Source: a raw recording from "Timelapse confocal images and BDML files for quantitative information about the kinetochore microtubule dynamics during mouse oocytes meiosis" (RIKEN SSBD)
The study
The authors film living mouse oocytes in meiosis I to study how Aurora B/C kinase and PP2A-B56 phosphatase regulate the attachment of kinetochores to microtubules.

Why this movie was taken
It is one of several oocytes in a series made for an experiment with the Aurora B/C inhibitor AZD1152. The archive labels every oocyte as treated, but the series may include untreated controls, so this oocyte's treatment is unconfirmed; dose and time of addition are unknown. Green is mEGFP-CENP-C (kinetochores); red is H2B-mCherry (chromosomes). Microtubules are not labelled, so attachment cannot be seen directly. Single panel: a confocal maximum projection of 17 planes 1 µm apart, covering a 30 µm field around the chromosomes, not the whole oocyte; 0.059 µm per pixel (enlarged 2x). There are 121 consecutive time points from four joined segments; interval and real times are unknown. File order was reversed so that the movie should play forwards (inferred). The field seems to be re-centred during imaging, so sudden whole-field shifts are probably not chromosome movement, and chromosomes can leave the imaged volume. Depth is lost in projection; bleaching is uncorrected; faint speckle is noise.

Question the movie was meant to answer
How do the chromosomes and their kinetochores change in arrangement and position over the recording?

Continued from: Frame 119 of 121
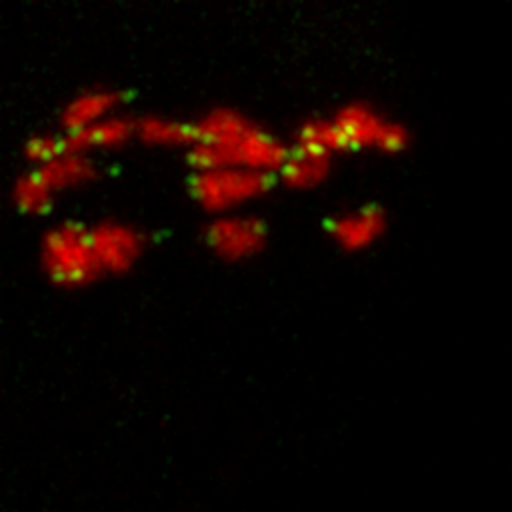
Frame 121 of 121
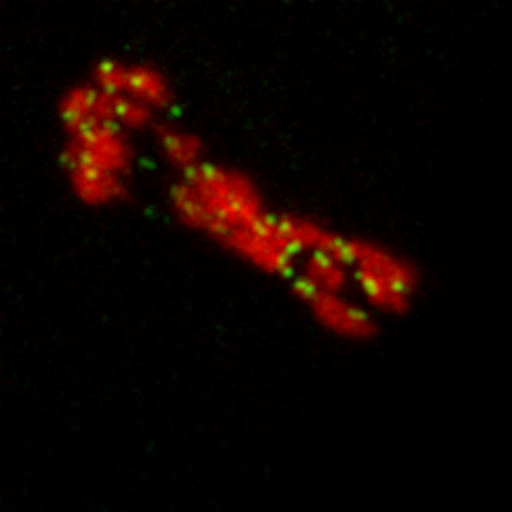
The oocyte ends the recording without ever forming a recognisable plate, its bivalents drawn into a narrow array along a probable spindle axis. By frame 120 the set and its central rods turn roughly 30–40° together, and while its length stays at 22–24 µm its width falls from about 11.5 to 9 µm. The lower bivalents close on the central group, and the two clumps at one end merge in projection. Rolling about the long axis could contribute. Central CENP-C ends lie along the array; in a plate seen edge-on they would lie across it. Near the far end, several doublets about 0.6 µm apart are probably sister kinetochores, and beside the separated cluster some CENP-C still extends beyond the chromatin toward the middle.

No clean separation of homologues into two groups is evident, but this may not be prometaphase any longer. Another oocyte of the series also goes from a ring without a plate to stretched bivalents and then a long, thin array, in a disorderly, anaphase-like elongation that ends with its chromatin drawn back into one mass. Two others, which lose their nucleolar rims at frames 8–9 like this one, align their bivalents and separate homologues only at frames 146–149. If the intervals match, this oocyte is probably entering an early, abnormal anaphase.

That would fit Aurora B/C inhibition. In other mouse oocytes, disabling both kinases removes the checkpoint kinase BUB1 from kinetochores, and misaligned, separated homologues and failed cytokinesis follow, as also with high-dose AZD1152 (PMC3937256). Without confirmed treatment or timing, unfinished prometaphase in an elongating spindle remains possible.

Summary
A mouse oocyte entering meiosis I must condense 20 bivalents, assemble an acentrosomal spindle, and direct homologous kinetochores to opposite poles. At frame 1, this oocyte is probably in prophase arrest, with about a dozen CENP-C clusters around two nucleoli. Nucleolar chromatin rims vanish between frames 7 and 8, chromatin draws together by frame 10, and compact bivalents emerge by frame 16. From frames 19 to 42, the bivalents disperse around a largely empty interior, probably over an unlabelled spindle, and all 20 become distinguishable. Many hold kinetochores inward and arms outward, while a few rods stay stretched 3–5 µm between CENP-C ends. Bivalents keep moving individually, and over frames 65–76 an overlapping pair crosses the interior. Two rods rotate together over frames 76–86, and the set narrows into a ring-like view by frame 106. Between frames 118 and 119 the set abruptly reorganises from about 13 by 20 µm to 11.5 by 24 µm, narrowing to 9 µm by frame 121. It never forms a recognisable plate, and homologues do not visibly separate into two groups. Only frame numbers are available, so durations and speeds are unknown.

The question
The movie answers the question partly. It shows kinetochore clusters dispersing (frames 1–25), bivalents spreading into a belt (25–61), persistent but incomplete co-orientation (66–91), and a final narrow array without a plate (119–121). Individual movements are clearest in frames 25–76. From frame 93, probable spindle tilting and overlap limit interpretation, and bivalents cannot be traced across frames 118–119. Stretch suggests opposing pulls but cannot prove attachment or bi-orientation. Three other oocytes of the series, of equally unconfirmed treatment, lose their nucleolar rims at frames 8–9. Two gather parallel, stretched bivalents by about frame 110 and separate homologues at frames 146–149; the third elongates into a disorderly array from about frame 120, as this one does. If the intervals match, this oocyte behaves like the third, failing to align and perhaps entering anaphase early. Misalignment and failed cytokinesis are known under high-dose AZD1152 (PMC3937256), but without a confirmed label this resemblance cannot assign the failure to Aurora B/C inhibition.

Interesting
1. The array narrows abruptly at frame 119, and some CENP-C lies up to about 1.5 µm beyond chromatin, against at most about 0.6 µm in earlier frames examined. This could be strong pulling in an elongating spindle or a premature, disorderly anaphase. Confidence is high for the reorganisation, moderate for the displacement, low for the cause. Image securin or cyclin B loss with labelled microtubules, and test whether blocking the APC/C prevents it.

2. Rod-like bivalents stay long while compact ones reorient; the long rod holds about 4.3–4.7 µm during frames 61–76. Crossover position may determine shape, so length alone need not mean tension. Confidence is high for the persistence, low for the explanation. Map crossovers with MLH1 in fixed prophase oocytes, identify chromosomes by FISH, and compare lengths with and without microtubules.

3. Two overlapping bivalents cross from one flank to the other (65–76), from about 8 µm on one side of the long rod to about 14 µm on the other. They may slide over the spindle's near or far face, or pass through it. Confidence is fairly high for the crossing, low for the route and motor. Track them in 3D with labelled microtubules, and deplete kinetochore or arm motors in turn.

